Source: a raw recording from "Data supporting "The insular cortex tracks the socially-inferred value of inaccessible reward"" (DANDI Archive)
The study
Male mice learned that a cue predicts a chocolate milkshake. On separate days they were tested with the reward out of reach while three, one or no other mice could get it; the archive also lists a free-access condition. Each session was followed by innocuous and painful stimuli. The authors ask how the insula represents a reward only others can reach, and whether exclusion changes responses to pain.

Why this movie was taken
It is one of many recordings, collected to compare these conditions; this one is the tone-only control, in which no mouse can reach the reward. Awake wild-type C57BL/6J male Cage19-M1 (highest social rank); anterior insular cortex, head-mounted one-photon miniscope through a GRIN lens. GCaMP7f brightens when neurons are active. Left: fluorescence. Right: the same field as dF/F against each pixel's 25th percentile in this clip, -4.0% (black) to +42.4% (white). The clip covers 59.7 s, from 40.7 min into a 54 min recording; 200 frames, about 0.3 s apart, each averaging 3 raw frames. Cue times and scale are not given. The stored movie is motion-corrected and apparently spatially filtered: dF/F is only relative, and dark halos may be artefacts. Bleaching is uncorrected.

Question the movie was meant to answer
What activity does the anterior insula show, where and when, in a session where no mouse can reach the reward?

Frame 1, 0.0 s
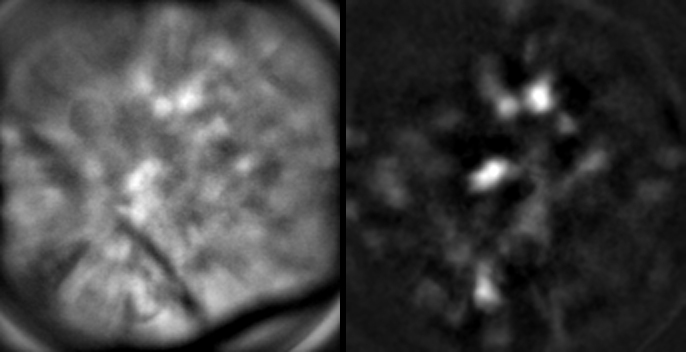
The anterior insula is in a sparse firing state as the clip opens: a few neurons, or tight groups of them, carry most of the calcium signal while most of the field sits near its own low baseline. This cortex combines taste and visceral input with pain, reward expectation and social signals, through excitatory pyramidal cells under local inhibition. When a neuron spikes, calcium enters through voltage-gated channels and GCaMP7f brightens. The rise takes a fraction of a second and the decay is slower, so each bright spot reports recent spiking, probably a burst.

The strongest sources are an elongated one near the centre, perhaps two touching cells, a neighbouring pair above it, and another beside the long blood vessel, which looks dark because haemoglobin absorbs light. Fainter patches and streaks between them may be dendrites, neuropil or out-of-focus cells, which one-photon imaging cannot separate. All these sources were already active at the start, so their onsets are unseen.

In this control no mouse can reach the reward, so the activity gives a reference for what the insula does without others' access. With cue and stimulus times unknown, I can't tell whether this firing is spontaneous or evoked. What follows will show whether these cells fire together or independently.

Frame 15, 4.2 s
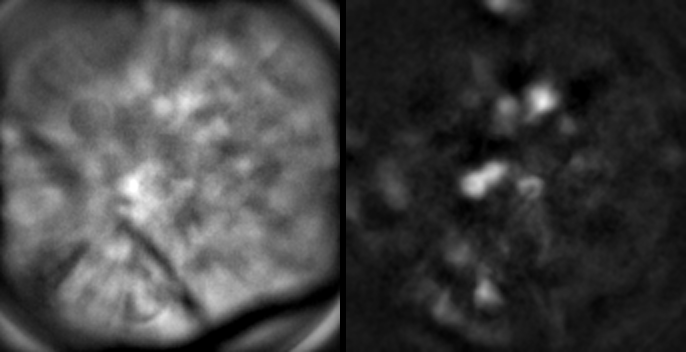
The active set is turning over cell by cell rather than rising or falling together. The elongated central source now behaves as two touching neurons, as suspected: one end dims while the other brightens until it matches or exceeds it, which a single soma would not do. Just beside them, a ring emerges by 1.5 s and persists. This is probably an in-focus neuron that has begun firing, its dark centre a nucleus that excludes GCaMP7f. A source at the top edge of the field also switches on by 1.5 s, and a weaker one strengthens near the vessel.

Meanwhile the upper pair and the cell beside the vessel lose only about a quarter of their signal in four seconds, and the streak to the upper pair's lower right nearly vanishes. In fly visual neurons jGCaMP7f halves in about 0.3 s [PMC10060165], so these slow declines fit firing that tapers off. Slow calcium clearance would look similar, so I can't read spike timing from them. With onsets and declines overlapping, this looks like differing drive to individual cells. The spatial filtering holds the field's mean nearly constant, so a uniform rise shared by the whole field would not show here.

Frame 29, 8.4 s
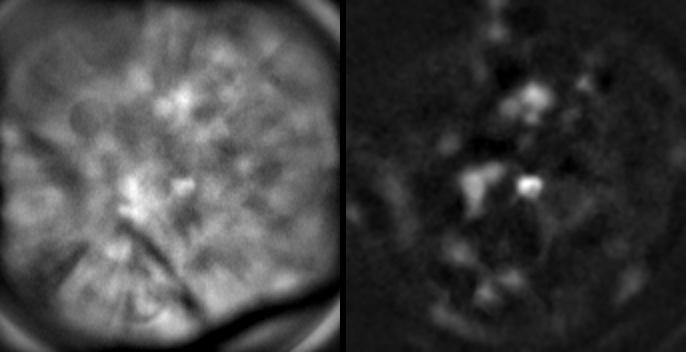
One neuron now dominates: the ring-shaped cell fades until about 6.3 s, then climbs over roughly two seconds to become the strongest source, bright enough to stand out in the raw fluorescence. A dip followed by a multi-second climb suggests a fresh, sustained bout of spiking, with calcium summing faster than it clears, rather than one isolated spike. Its dark centre partly fills, probably with blurred light from cytoplasm above and below the nucleus. Faint threads below it could be dendrites, but I can't assign them to this cell.

The central pair slowly dims as a third lobe appears below it from 7.8 s, probably another neuron or a proximal dendrite. The upper pair gains a small neighbour by 6.3 s, while a diffuse patch beyond the ring cell, probably out-of-focus cells or neuropil, rises and fades. Weak sources appear late toward the top and the lower right edge. These staggered onsets strengthen the case for cell-specific drive over a shared population event.

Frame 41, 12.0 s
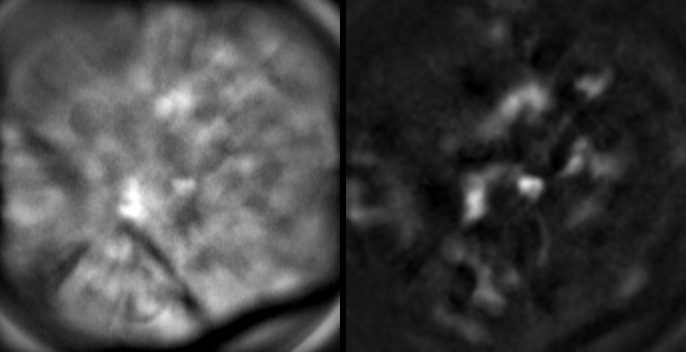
Activity spreads to neurons on the far side of the ring cell, while that cell holds a plateau. The ring cell peaks near 9.3 s and dims only slightly by 12 s, so it is probably still spiking: GCaMP7f would otherwise have lost much of its signal. The third lobe below the central pair brightens until about 10.8 s and outshines the pair, which favours a separate neuron over a dendrite of either cell.

Beyond the ring cell, a narrow source and a blurrier neighbour emerge from 9.0 to 10.2 s and stay on, probably a cell or process nearer focus beside deeper cells or neuropil. Above them, the weak source near the upper pair strengthens from 10.8 s. The upper pair itself gains a diffuse tail, while the cell beside the vessel and the top-edge source fade. Late patches at the flank margin could be out-of-focus activity or a change in blood absorption; sideways tissue shift is too small to make them. Recruitment thus remains staggered, with some neighbours active together for seconds.

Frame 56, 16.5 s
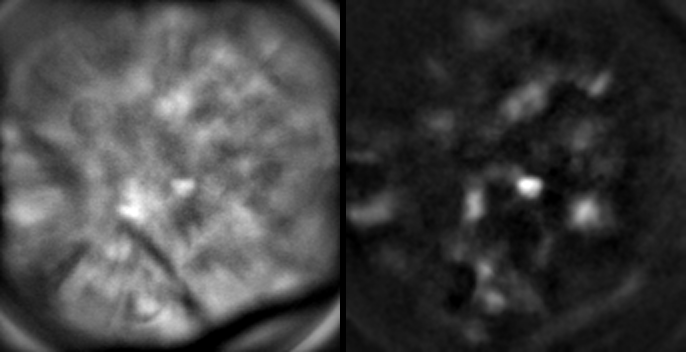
The ring cell begins a second bout, so its firing looks episodic rather than one sustained plateau. It loses signal until about 14.5 s, then climbs over roughly two seconds back to about the level of its first peak, as expected when spikes arrive faster than calcium is cleared.

Its neighbours swap roles. The narrow source beyond it fades between 12.6 and 15 s, while a separate source below that one grows from a faint streak at 12 s into a strong, soft-edged spot by 14.4 s and stays on. This is probably a soma slightly out of focus, with spiking that keeps its calcium high. Elsewhere, the small neighbour of the upper pair and a branched cluster beside the vessel brighten around 13.5 to 14.4 s and then weaken, while the central group declines slowly. From about 15.3 to 16.5 s, three separated sources begin a faint climb: a broad one above the soft-edged soma, a large one toward the top and a small one just above the central group. A few sources therefore overlap, but their different durations still argue against one shared event. The margin patch peaks near 15 s; sideways shift is too small to explain it, but out-of-focus cells or blood could.

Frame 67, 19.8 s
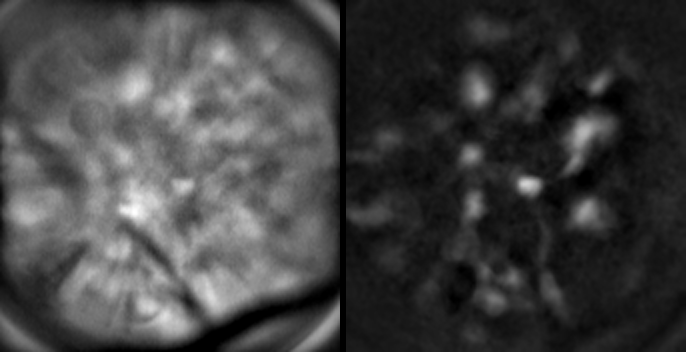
Three separated neurons climb over the same three seconds, with no sign that a common signal started them. Beyond the ring cell, the broad source above the soft-edged soma is already rising at 16.5 s and reaches its peak by 19.8 s. A large source toward the top and a small one just above the central group, both faint at 16.5 s, keep climbing to the end of the interval. Their gradual climbs suggest repeated spiking that accumulates calcium. Overlapping input could do this, but neurons firing independently at the pace seen here would overlap as often, so chance is enough.

A narrow, tapered extension joins the broad source between 19.2 and 19.8 s. This late, fast onset suggests a separate cell or process, probably the narrow source active near 10–12 s firing again, but a dendrite is possible. From 18 s, the thread below the ring cell and the patch at its far end become clearer while that soma dims, so they probably do not simply follow its firing. With the soft-edged soma also weakening, recruitment is partial rather than field-wide.

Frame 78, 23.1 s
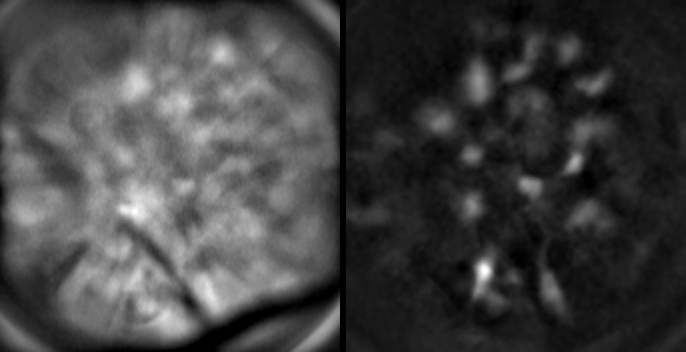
A neuron in the branched cluster beside the vessel starts a strong bout while the recent overlapping ramps break up. It switches on between 20.4 and 21.0 s and climbs to a peak near 22.5 s, overtaking the slowly fading ring cell. That steep climb, with little loss by 23.1 s, suggests a dense burst followed by continued spiking.

Of the three ramping sources, the broad one fades steadily while the other two dim only slightly, so any common input did not keep them in step. The narrow source attached to the broad one dips near 21.6 s, then brightens sharply by 22.5 s. Opposite changes favour a separate cell or process over that source's dendrite.

Toward the top and on the flank away from the ring cell, several weak sources strengthen from 21.9 to 23.1 s, as does the patch at the thread's far end. They overlap, but no more tightly than independently timed neurons would, so this needs no shared drive.

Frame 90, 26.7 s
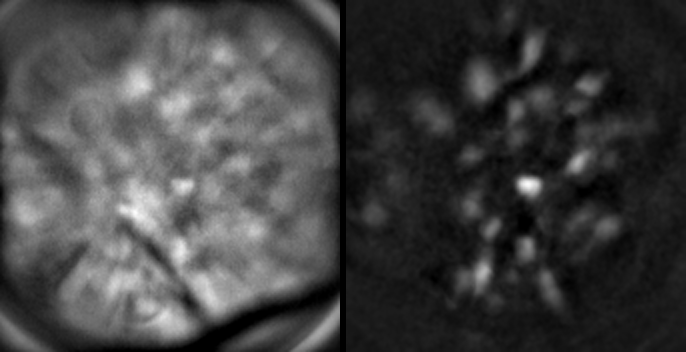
The ring cell enters a third bout as the vessel-side neuron's burst winds down. Its GCaMP7f signal climbs from about 23.7 s, peaks near 25.5 s and then stays high, so spiking probably continues. Its bouts recur after roughly eight to nine seconds, but three are too few to call a rhythm.

The thread below it fades by 25.5 s as the soma brightens, and the patch at the thread's far end dims too. That fits a process linked to the patch rather than a dendrite driven by the ring cell, although the dark halo around this bright soma could hide part of it.

Two sources between the ring cell and the vessel-side cluster emerge around 24.3 to 24.9 s and strengthen, probably neurons joining at overlapping times. An elongated source near the top brightens at 26.1 s, and a compact spot in the soft-edged soma's region only at 26.7 s. Recruitment therefore remains staggered, with no field-wide surge.

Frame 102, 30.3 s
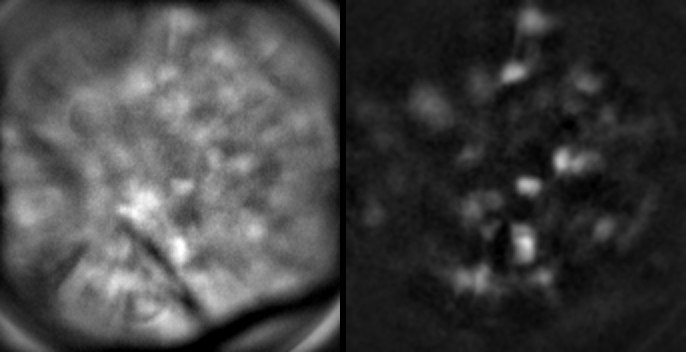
Activity passes to other neurons as the ring cell's third bout tapers. The ring cell loses signal slowly from 26.7 s and is still bright at 30.3 s, so its spiking probably thins out rather than stops. A neuron between it and the vessel-side cluster climbs over about three seconds into one of the strongest sources, as calcium from repeated spikes accumulates.

The narrow source beyond the ring cell peaks near 27.6 s, then dims as a lobe on its near side appears at about 28.5 s and overtakes it by 30.3 s. This exchange favours two adjacent cells over one soma.

Toward the top, the elongated and large sources fade before an edge source emerges by 28.5 s and a compact soma at about 29.4 s. Faint strands between these two by 30.3 s could be dendrites. The three late onsets fall within about a second, but a cluster of three is no more than independent timing would give, and many other sources fade meanwhile.

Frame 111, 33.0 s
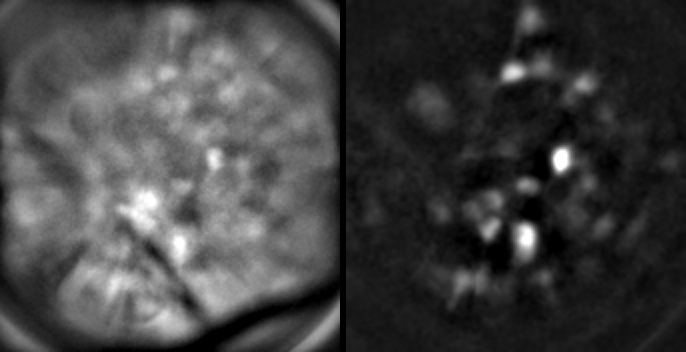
A single neuron beyond the centre now fires hard enough to dominate the field. The near-side lobe that appeared at about 28.5 s climbs from 30.3 s to the display ceiling by about 32.1 s, so any later rise is hidden, and it stands out in the raw fluorescence too. A climb this long probably reflects sustained, high-rate spiking. The narrow source touching it fades almost completely, strengthening the two-cell reading.

The strong source bordering the vessel also brightens, but its peak moves from its lower end to its upper part, probably because two overlapping cells contribute unequally. A wedge-shaped source beside it strengthens from about 31.8 s, while the ring cell, between it and the dominant cell, dims.

Toward the top, a neighbour of the compact soma appears by 31.2 s, peaks near 31.8 s and weakens as that soma dips and recovers. These opposing changes suggest separate cells with different drive; competition through inhibition is possible but untested here. The two brightest cells stand out, yet they do not silence the rest: about 15 sources stay active throughout, and the number of strong ones grows.

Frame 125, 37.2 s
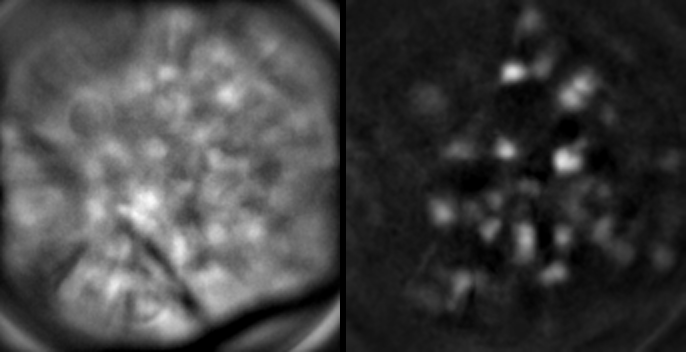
The two brightest neurons wind down while others join, so the signal is shared slightly more widely. The dominant cell drops below the display ceiling and the strong source bordering the vessel fades steadily, so both are probably firing less, while GCaMP7f's slow decay smooths the decline.

On the dominant cell's far side, where the narrow source had faded, a partner returns from 33.6 s and nearly matches it by 36.6 s. This reversed exchange again favours two adjacent cells. A short extension that becomes clear from about 35.1 s may be a dendrite.

A neuron between the dominant cell and the opposite flank switches on from about 33 s and stays bright, and another beyond the vessel-side source peaks near 36 s. Above the dominant cell, one of a touching pair climbs from about 36 s and is among the brightest sources by 37.2 s. A compact cell beside the vessel-side source emerges from about 36 s. Toward the top, the compact soma dips near 34.2 s as its neighbour peaks, then recovers, repeating their earlier opposition, although spatial filtering could exaggerate it. Recruitment remains staggered over seconds.

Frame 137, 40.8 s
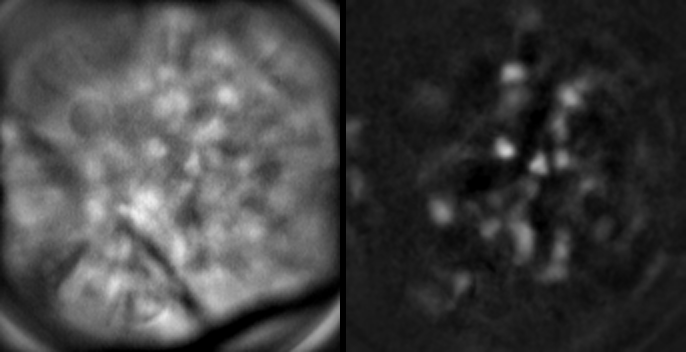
A newly recruited neuron takes over beside the formerly dominant cell as that cell's bout winds down. It emerges by about 37.8 s as a faint triangle and climbs to a strong source by 40.2 s, also visible in the raw fluorescence, so it is probably firing repeatedly while calcium accumulates. Its shape would suit a pyramidal soma, but filtering and neighbouring halos could sculpt it. The dominant cell declines over the same seconds and its far-side partner fades faster, again favouring separate cells. Handover through local inhibition is possible but untested.

A faint strand runs from the triangle's apex toward the pair above by 39.0 s. It could be an apical dendrite, although the beaded sources nearby at 40.2 to 40.8 s may be other cells or processes.

The neuron toward the opposite flank strengthens again until about 40 s, and a diffuse patch rises below the compact soma. Beside the vessel-border source, a second small cell switches on from 37.2 s next to the one recruited just before. Many other sources fade, so recruitment remains selective.

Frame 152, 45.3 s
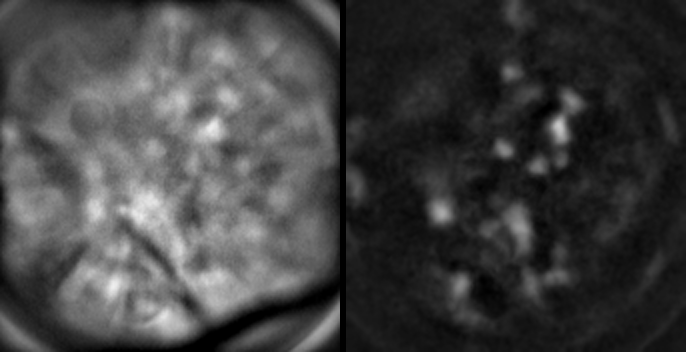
A neuron in the chain between the triangular cell and the upper pair takes over as the strongest source. It was only a faint bead at 40.8 s, brightens by 41.4 s and peaks near 42.3 to 43.2 s, clearly visible in the raw fluorescence too. That steep rise, then slow decline, suggests a dense burst followed by continued spiking. The triangular cell and its bright neighbours on both sides fade meanwhile, so the bead is more likely a separate neuron than part of the triangular cell's dendrite.

The elongated source bordering the vessel broadens and brightens, especially its upper part, until about 43.8 s, then weakens, fitting overlapping cells with different drive. The soft source toward the opposite flank dips until about 43 s and recovers by 45.3 s, perhaps a new bout.

From about 44.7 to 45.0 s, two patches near the vessel begin to brighten together on either side of a darkening zone. The vessel itself stays in place, so tissue shift is unlikely and these are probably neurons starting to fire. The dark zone between them deepens as they brighten, as expected of a filtering halo.

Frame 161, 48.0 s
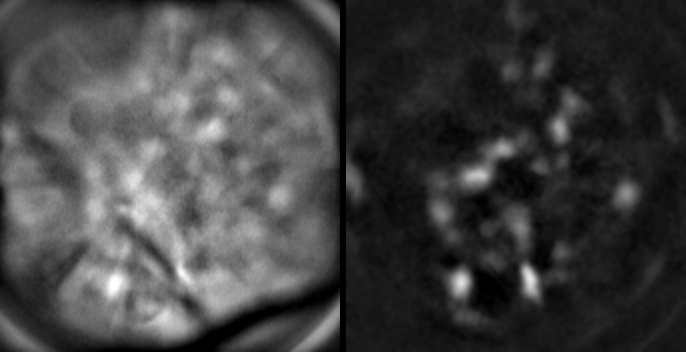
Several widely separated neurons ramp up within about two seconds, though not in step. The two patches beside the vessel keep climbing, and a rounded source on the far flank follows from about 45.3 s. An elongated source beside the soft one starts near 45.9 s, and another near the top appears at 46.2 to 46.5 s, peaks by 47.1 s and weakens. The elongated and far-flank sources also stand out in the raw fluorescence, and their climbs of about two seconds suggest calcium summing over repeated spikes. Shared input could recruit distant cells this way, but independently timed neurons would coincide as often, so I can't infer a common drive.

The patches near the vessel brighten steadily rather than flickering, while the vessel barely moves, so neuronal firing is the best reading. The narrow one peaks by about 47.7 s and hugs the vessel edge, however, so changing blood absorption could still contribute.

Meanwhile the chain neuron, the soft source and the central elongated source all fade. Recruitment therefore remains selective rather than field-wide.

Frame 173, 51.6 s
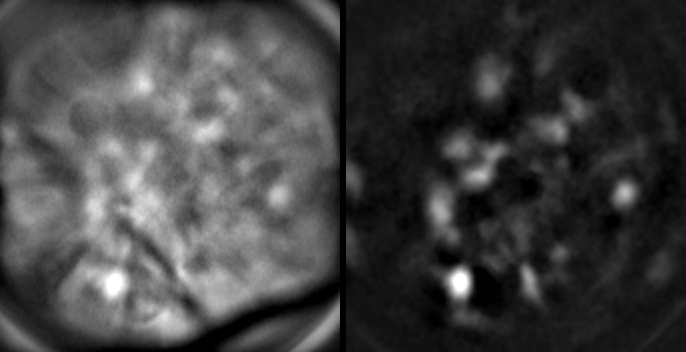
The cells that ramped up together near 46 s now part ways, so any shared input did not keep them in step. The far-flank neuron edges up to a plateau, probably still spiking, while the elongated source beside the soft one peaks around 49.2 to 49.8 s and then fades. The compact patch near the vessel changes little until about 49.8 s, then climbs close to the display ceiling and stands out in the raw fluorescence, as the narrow patch along the vessel edge dims. A single tissue shift is less likely to explain this divergence, so the compact patch is probably a neuron firing strongly; the narrow one remains ambiguous.

New recruitment is again staggered. A neighbour of the elongated source emerges by 49.2 s, and a broad source toward the top by 50.4 s, probably a slightly out-of-focus soma. The soft source dips, then rises again from 50.4 s, consistent with another bout. A lobe appears beside the fading chain neuron, probably a separate cell or process.

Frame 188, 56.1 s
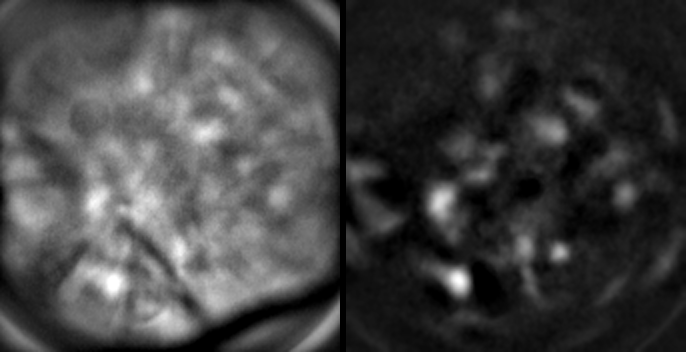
Firing shifts back to the soft source on the flank, whose new bout builds slowly. Its signal climbs from 51.6 s to about 54.6 to 55.2 s and then eases slightly. Its upper part gains most, and this gradual rise fits repeated spiking that keeps adding calcium. The compact neuron near the vessel stays very bright, so it is probably still firing. A faint extension becomes clearer on its outer side by 54 s, perhaps a dendrite or a neighbouring cell.

Cells recruited earlier decline at different rates: the far-flank neuron loses its plateau, and the broad source toward the top and the elongated source and its neighbour all fade. Across the vessel, a small compact source strengthens from about 54 s, and another appears beside it from 55.2 s as the narrow vessel-edge patch weakens, probably separate neurons starting up.

Patches around a dark zone at the flank margin brighten from about 54 s, with streaks at the opposite margin. Sideways tissue shift is too small to produce them, so they may be out-of-focus cells or neuropil, though a focus or blood-volume change cannot be excluded.

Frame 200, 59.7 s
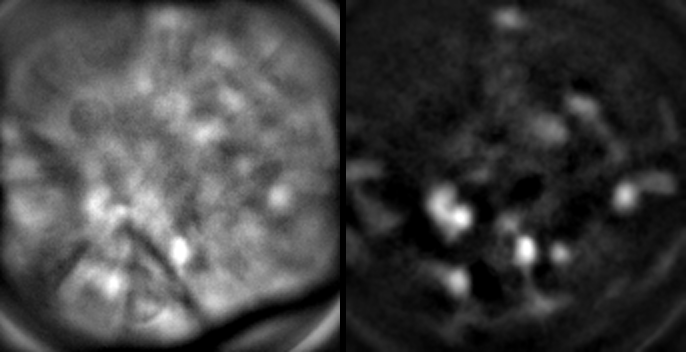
Several separated neurons ramp up as the clip ends, overlapping in time but not in step. The neuron beside the long vessel that appeared near 55 s climbs steadily for over three seconds to the display ceiling and stands out in the raw fluorescence, so it is probably firing repeatedly. It lies where a source brightened near 29 s, so the same cell has probably been recruited again. A process-like thread leading away from it does not brighten in proportion, so its ownership is uncertain.

The soft flank source resolves into at least two units: a compact lobe grows throughout the interval and outshines the upper part by 59.7 s, favouring a separate neuron. The far-flank neuron dips, then begins a new bout near 58 s as a patch appears beside it. A top-edge source also rises, while the compact neuron near the vessel fades.

Across this minute, the insula shows sparse bouts lasting seconds in shifting subsets. The resolvable neurons never brighten together, but filtering would hide a rise spread evenly over the field. Without event times, I can't link them to cues or stimuli.

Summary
Anterior insula neurons fire in bouts lasting seconds, and the active subset keeps changing. Spiking admits calcium, GCaMP7f brightens, and repeated spikes add up into slow climbs; the declines, typically halving over five to six seconds, fit tapering firing or slow calcium clearance. The clip opens with a few strong sources near the centre, in the upper pair and beside the vessel. The ring-shaped cell then fires three bouts, peaking near 9, 16.5 and 25.5 s, and falls silent by about 40 s. Three separated neurons ramp over 15–20 s but soon part. A neuron beyond the centre dominates at about 32–34 s, followed by the triangular cell near 40 s and a chain neuron near 42–43 s. Distant cells start within two seconds around 45–46 s, then diverge. By 59.7 s a neuron beside the vessel, a cluster on the flank and the far-flank neuron are bright. The resolvable cells never fire as one, but filtering holds the field's mean constant, so a uniform surge would be hidden. Changing input and local inhibition could drive these handovers; the movie measures neither.

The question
Partly. With no mouse able to reach the reward, this insula shows sparse activity scattered through most of the field: about 8 to 19 of 57 detected sources are active at any moment, with strong ones at the centre, upper pair, vessel and flank. The 0.0, 16.5, 30.3, 45.3 and 59.7 s frames show different active sets, with some members recurring. Onsets cluster no more than independently timed neurons would. Two companion minutes, one from this mouse while excluded with one other mouse fed, and one from another tone-only mouse, show the same staggered pattern without excess synchrony, so nothing here marks the condition; one minute each cannot test for a difference. Without event times, spontaneous firing cannot be separated from tone or stimulus responses. One-photon blur leaves some cells unresolved, and the within-clip baseline can hide steadily active cells.

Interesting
1. Bouts recur in the same places. The ring cell starts a bout every eight to nine seconds, three times, then stops; the lower vessel-border spot that rises near 29 s returns in the same place at 55–59.7 s. This could mean stable cells are re-recruited. Confidence is high for the ring cell and moderate for the vessel spot; three bouts do not make a rhythm. Test with extracted traces over the whole session, aligned to breathing, licking and arousal.

2. Adjacent sources sometimes trade activity: the narrow source and its near-side lobe (28–36 s), and the compact soma and its neighbour (31–34 s). Residual tissue shift does not follow the compact soma's dips. Different inputs or local inhibition could explain the trades. Confidence is low, because filtering halos can create opposition. Test by demixing raw data, then two-photon imaging while silencing interneurons.

3. Activity looks uncoordinated across the field: distant neurons that start together near 16 and 45 s soon diverge, and such coincidences are no commoner than in time-shuffled traces. Cell-specific drive would explain this. Confidence is moderate, since one minute holds few onsets and filtering removes broad shared signals. Test over the whole session, with unfiltered data and tone times.

